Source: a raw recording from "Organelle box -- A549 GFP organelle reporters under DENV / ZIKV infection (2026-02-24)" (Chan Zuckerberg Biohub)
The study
Live A549 human lung adenocarcinoma cells, each well carrying one GFP-tagged organelle marker, were imaged in 3D every 6 h under four conditions: two uninfected replicate wells, dengue virus and Zika virus. The collection allows organelle markers to be compared across these conditions.

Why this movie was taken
It is one of 9 fields from the dengue well (C3) with the VPS35 marker; this marker was also filmed in a Zika well (D3) and uninfected wells (A3, B3). Left panel: GFP-tagged VPS35, a marker for retromer/endosomes, as a maximum projection that may not span the whole cell depth, shown with gamma 0.7; the brightest parts can saturate. Right panel: label-free phase of the same field, one plane, reconstructed from brightfield. Spinning-disk confocal, 0.352 µm per pixel. Only 4 frames, at 0, 6, 12 and 18 h after the first; filming began a few hours after virus was added, and the dose is not given. No channel shows which cells are infected. Cells can move, divide or detach unseen between frames. Contrast is fixed; bleaching, drift and focus are uncorrected. Fields of one well may overlap and are not independent replicates.

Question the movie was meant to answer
Over 18 h in a dengue-exposed well, do the VPS35 signal and the cells' appearance change or stay the same, and does this differ from the uninfected and Zika wells?

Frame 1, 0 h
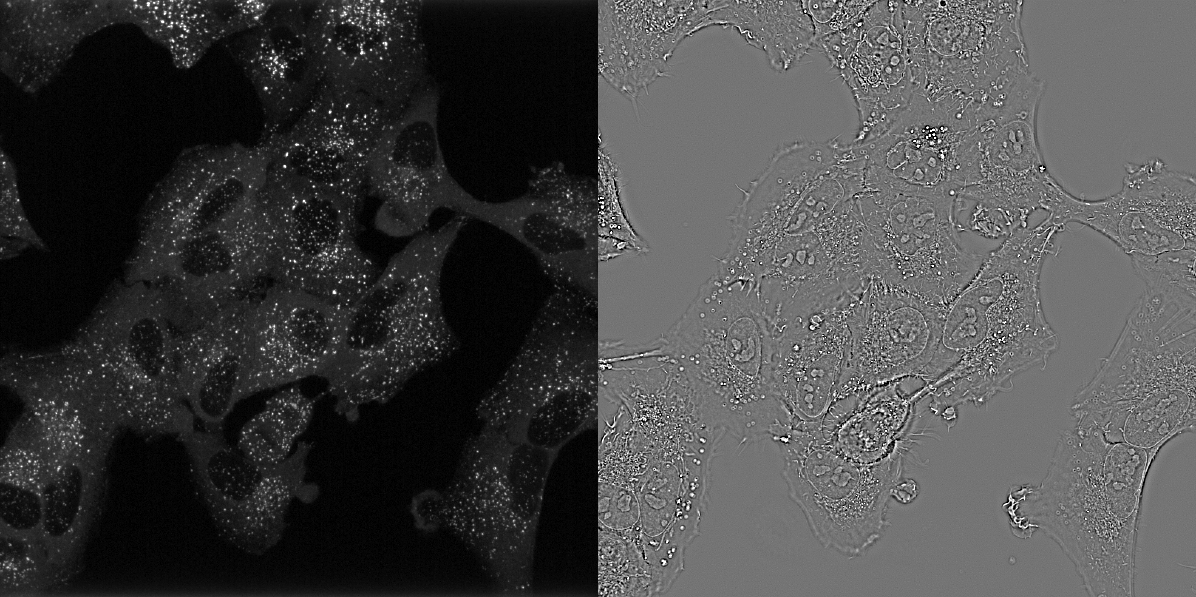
These A549 cells hold retromer in the two pools expected of working endosomal sorting, with no obvious sign yet of damage attributable to virus. VPS35 is the core subunit of retromer, which cycles between the cytosol and early-to-late endosomes, where it helps pull receptors out of the degradative route and return them to the Golgi or plasma membrane. Both pools are visible: a dim cytosolic haze that leaves the nuclei dark, and many hundreds of separate puncta, probably retromer-coated endosomes. The puncta reach the cell margins but crowd beside many nuclei, most densely in some cells at the top of the field, as expected if dynein gathers endosomes toward the microtubule-organizing centre; those lying over nuclei are probably above or below them in the projection. Puncta brightness and density differ from cell to cell, which could reflect expression or cell thickness as easily as infection. Uninfected fields at this time show the same two pools and the same variety.

In phase, most cells are flat and spread in joined islands, with clear nucleoli. One compact cell at the island's lower edge and a vesicle-filled one higher up look different, but stress, division or ordinary variation could explain them.

Dengue is known to enter through endosomes and then replicate on ER membranes, so the experiment asks whether retromer endosomes cluster, enlarge or disperse as infection proceeds. Virus was added hours ago, so this is not a pre-infection baseline.

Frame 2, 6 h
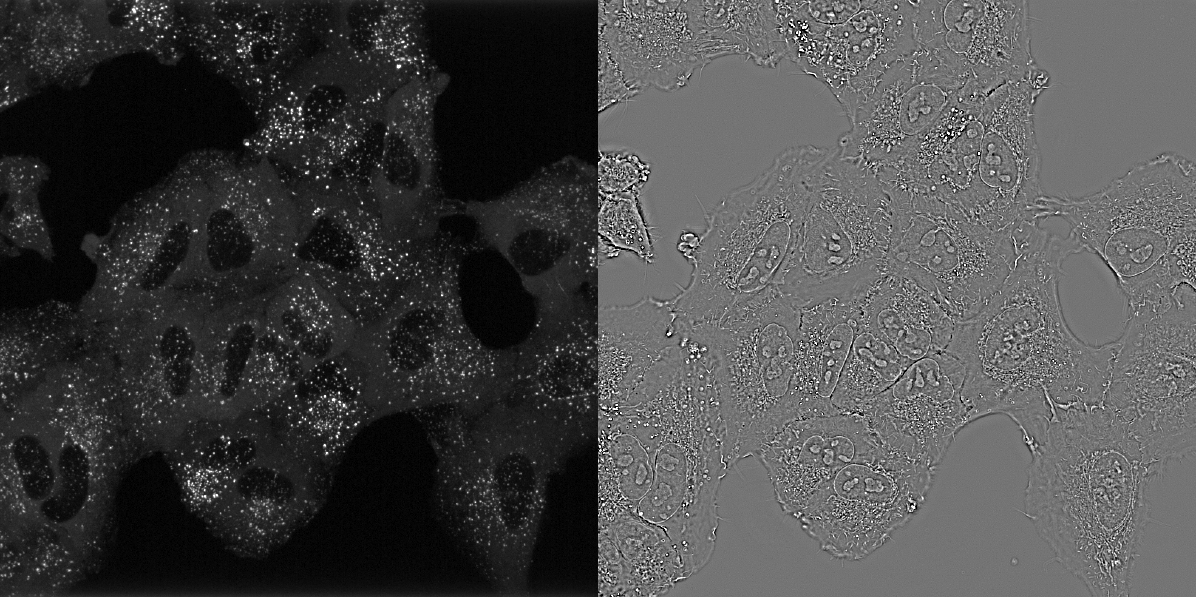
The cells stay healthy enough to spread and make contacts, while retromer endosomes are packed tightly in a few of them at the lower edge. Cells now cover about 70% of the field, up from 58%. The central island, tied to its neighbours on the right only by a thin bridge before, has broadened and met them lower down as well, enclosing a cell-free gap. The compact cell at its lower edge is no longer recognisable, and flat cells occupy that region. It may have respread or divided, which makes its earlier shape a weak sign of damage. Small neighbouring cells in the centre could be recent daughters, but no mitosis was caught.

Two cells near the lower edge now pack bright VPS35 puncta into a dense patch beside the nucleus, about twice as concentrated as anything in that region at 0 h, and one of them has a three-lobed nucleus. Other cells keep their puncta scattered. Patches as dense already existed in cells at the top of the field at 0 h, so this is a familiar state reached by different cells rather than a new one. Dynein-driven transport toward the centrosome could do this, and so could cell-cycle stage, a change of shape or infection. The puncta remain discrete and the cytosolic haze persists, so retromer has not broadly left endosomes. With cells rearranged and infection unmarked, this patchy clustering cannot be assigned to dengue.

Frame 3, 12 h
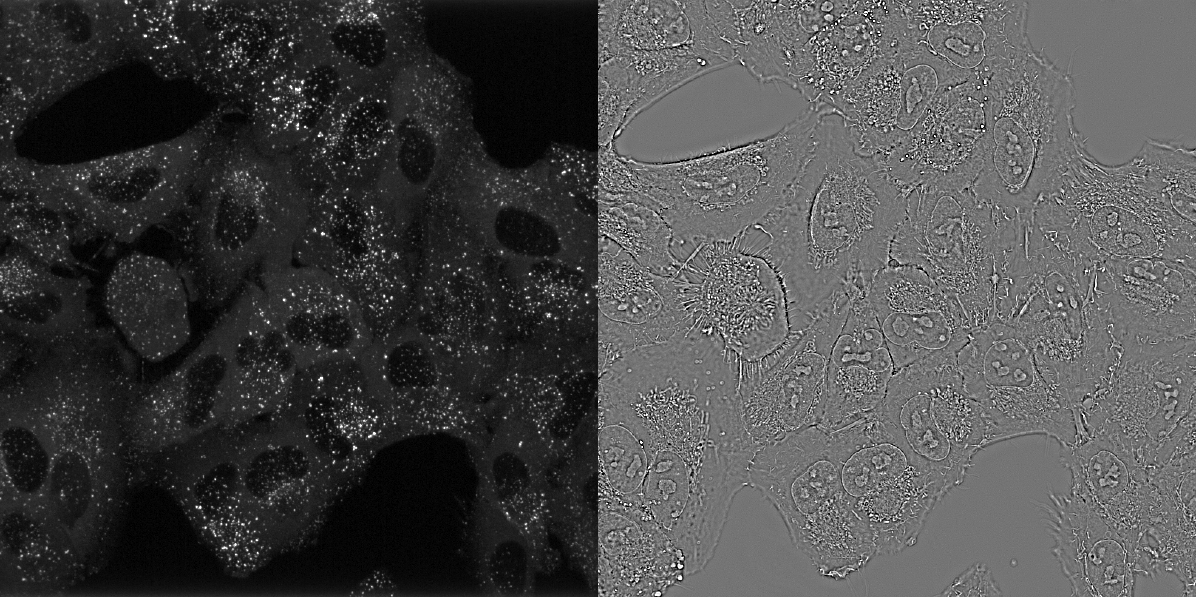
One cell has rounded up, most likely entering or in mitosis, while its neighbours keep growing and spreading. This cell has pulled in to a smooth oval about 38 by 26 µm, leaving fine retraction fibres across the space it vacated. It shows no dark nucleus: the VPS35 haze fills it almost evenly, with only a small dimmer spot, as expected once the nuclear envelope breaks down and cytosolic protein mixes through the former nuclear space. A tall cell could also hide its nucleus in the projection, and no chromosome plate is visible, so mitosis and its stage remain uncertain. Its puncta are scattered rather than gathered beside a nucleus; in other cells RAB5 endosomes gather at the spindle poles before envelope breakdown and then disperse (PMC6163544). Rounding before death or detachment is possible, but there is no blebbing, and an uninfected well also holds a rounded, haze-filled cell.

Elsewhere, the sheet has closed the gap on the right and reduced the upper-left space to an oval hole. Retromer puncta remain discrete. Of the two lower-edge patches, one has spread slightly and the other stays as dense as before, cradled in the dent of a kidney-shaped nucleus. A few other cells in the centre also have indented nuclei with granular organelles and puncta in the hollow, probably around the centrosome. Clustering is therefore maintained locally without progressing across the field. Continued spreading argues against widespread cytopathic damage, but cannot show which cells are infected.

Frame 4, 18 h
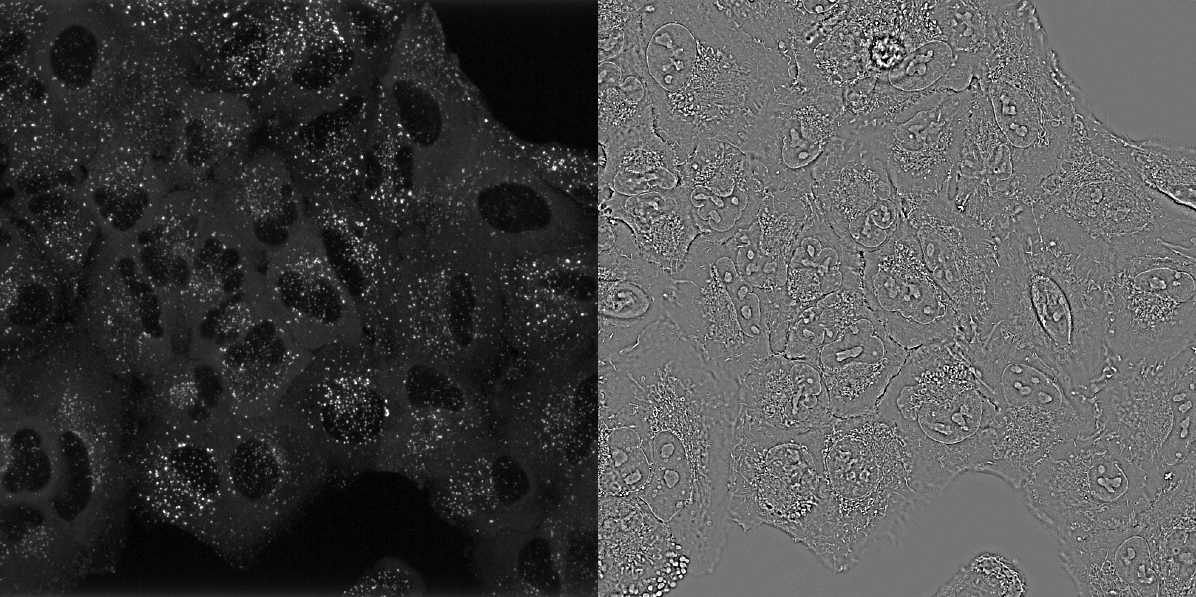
The monolayer keeps filling in, now covering nearly 90% of the field, and the rounded cell has divided or respread. Its oval and retraction fibres are gone, the upper-left hole has closed, and a crowd of small, spread cells occupies the region. Some may be its daughters, but six hours unseen leaves their identities uncertain, and neighbours could have moved in.

Several of these cells have lobed or kidney-shaped nuclei, with VPS35 puncta gathered in the indentation. This fits endosomes collected around a centrosome that dents the nucleus, and recent division or crowding could contribute. In A549 cells infected with Zika or West Nile virus, replication vesicles gather at the microtubule-organizing centre on one side of the nucleus (PMC13288479), so a viral contribution is conceivable. However, indented nuclei were already present in this field at 6 and 12 h, and uninfected fields at 18 h also hold kidney-shaped nuclei with puncta in the hollow; the ER is unlabelled.

Retromer puncta remain discrete above a cytosolic haze. One lower-edge patch has loosened, but a cell beside it still carries a dense cap of puncta over its large nucleus, so no field-wide redistribution is evident. A cell at the lower left has filled its margin with bright round bodies, a few of which were there at 12 h. They are as optically dense as nucleoli, so lipid droplets are likelier than fluid vacuoles; uninfected cells can look the same. A granular body at the top may mark local stress or debris. None of this can be assigned to dengue.

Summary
Retromer, marked by VPS35, cycles between the cytosol and endosomes, where it rescues receptors from degradation. Throughout the movie A549 cells keep both pools: a dim cytosolic haze and many discrete puncta, probably endosomes, often gathered beside the nucleus. At 0 h the cells form flat, loosely linked islands covering 58% of the field; by 18 h they cover 88%. Dense juxtanuclear patches, probably built by dynein-driven transport, are present in upper cells at 0 h and in two lower-edge cells at 6 h; one of these loosens by 18 h, while a dense patch persists in its neighbourhood. At 12 h one cell has rounded up, with VPS35 haze filling its nuclear region and puncta scattered through it, most likely in mitosis. By 18 h that cell's region holds small, spread cells, and several nuclei are lobed, with puncta in their indentations, as a few already were at 6 and 12 h. One lower-left cell accumulates bright round bodies, probably lipid droplets, from 12 h. The system as a whole remains a growing monolayer with working-looking endosomes, although trafficking itself was not measured.

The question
The movie answers the question partly. VPS35 stays punctate in all four frames, with no field-wide clustering, enlargement or loss. Over 18 h puncta per cell area fall about 7% and the brightest signal about 16%. Two uninfected fields fall by 8–12% and 9–15%, a second dengue field by 19% and 17%, and two Zika fields by 7–18% and 15–24%. These ranges overlap, and bleaching, focus or crowding could cause such drops, so no dengue-specific change in VPS35 is seen. Cell appearance changes mainly through spreading and crowding, and the uninfected fields fill in likewise (to 89–93%). Kidney-shaped nuclei with puncta in the hollow, rounded cells and droplet-rich cells all occur in uninfected wells too; whether lobing is commoner with virus was not resolved by a rough outline measure. No widespread cytopathic damage is visible here. Only one or two fields per well were compared, infected cells are unmarked and may be few, so stability does not show that dengue leaves retromer unaffected.

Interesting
1. The rounded cell at 12 h has ordinary puncta, slightly more per area than its neighbours, but lacks the brightest ones. Retromer may partly leave endosomes in mitosis, or large endosomes may fragment; height and projection could also explain it. Mitosis is likely, retromer release speculative. Image full stacks every few minutes with a DNA dye and an endosomal membrane marker.

2. Lobed nuclei cradle VPS35 puncta, most clearly at 18 h. Centrosomal endosome clusters, crowding or recent division could dent nuclei, and their presence in uninfected fields shows virus is not required, though viral membranes could add to it. The association is visible, its cause uncertain. Stain centrosome, lamin, ER and dengue NS3 or dsRNA, and score density-matched uninfected cells.

3. A large lower-left cell appears to keep two nuclei from 0 to 18 h. It may be binucleate after failed cytokinesis or fusion and no longer cycling, though a faint border could be missed. I am moderately sure of two nuclei in one cell, unsure of arrest. Test with a membrane label, a cell-cycle reporter and frequent imaging, including uninfected wells.

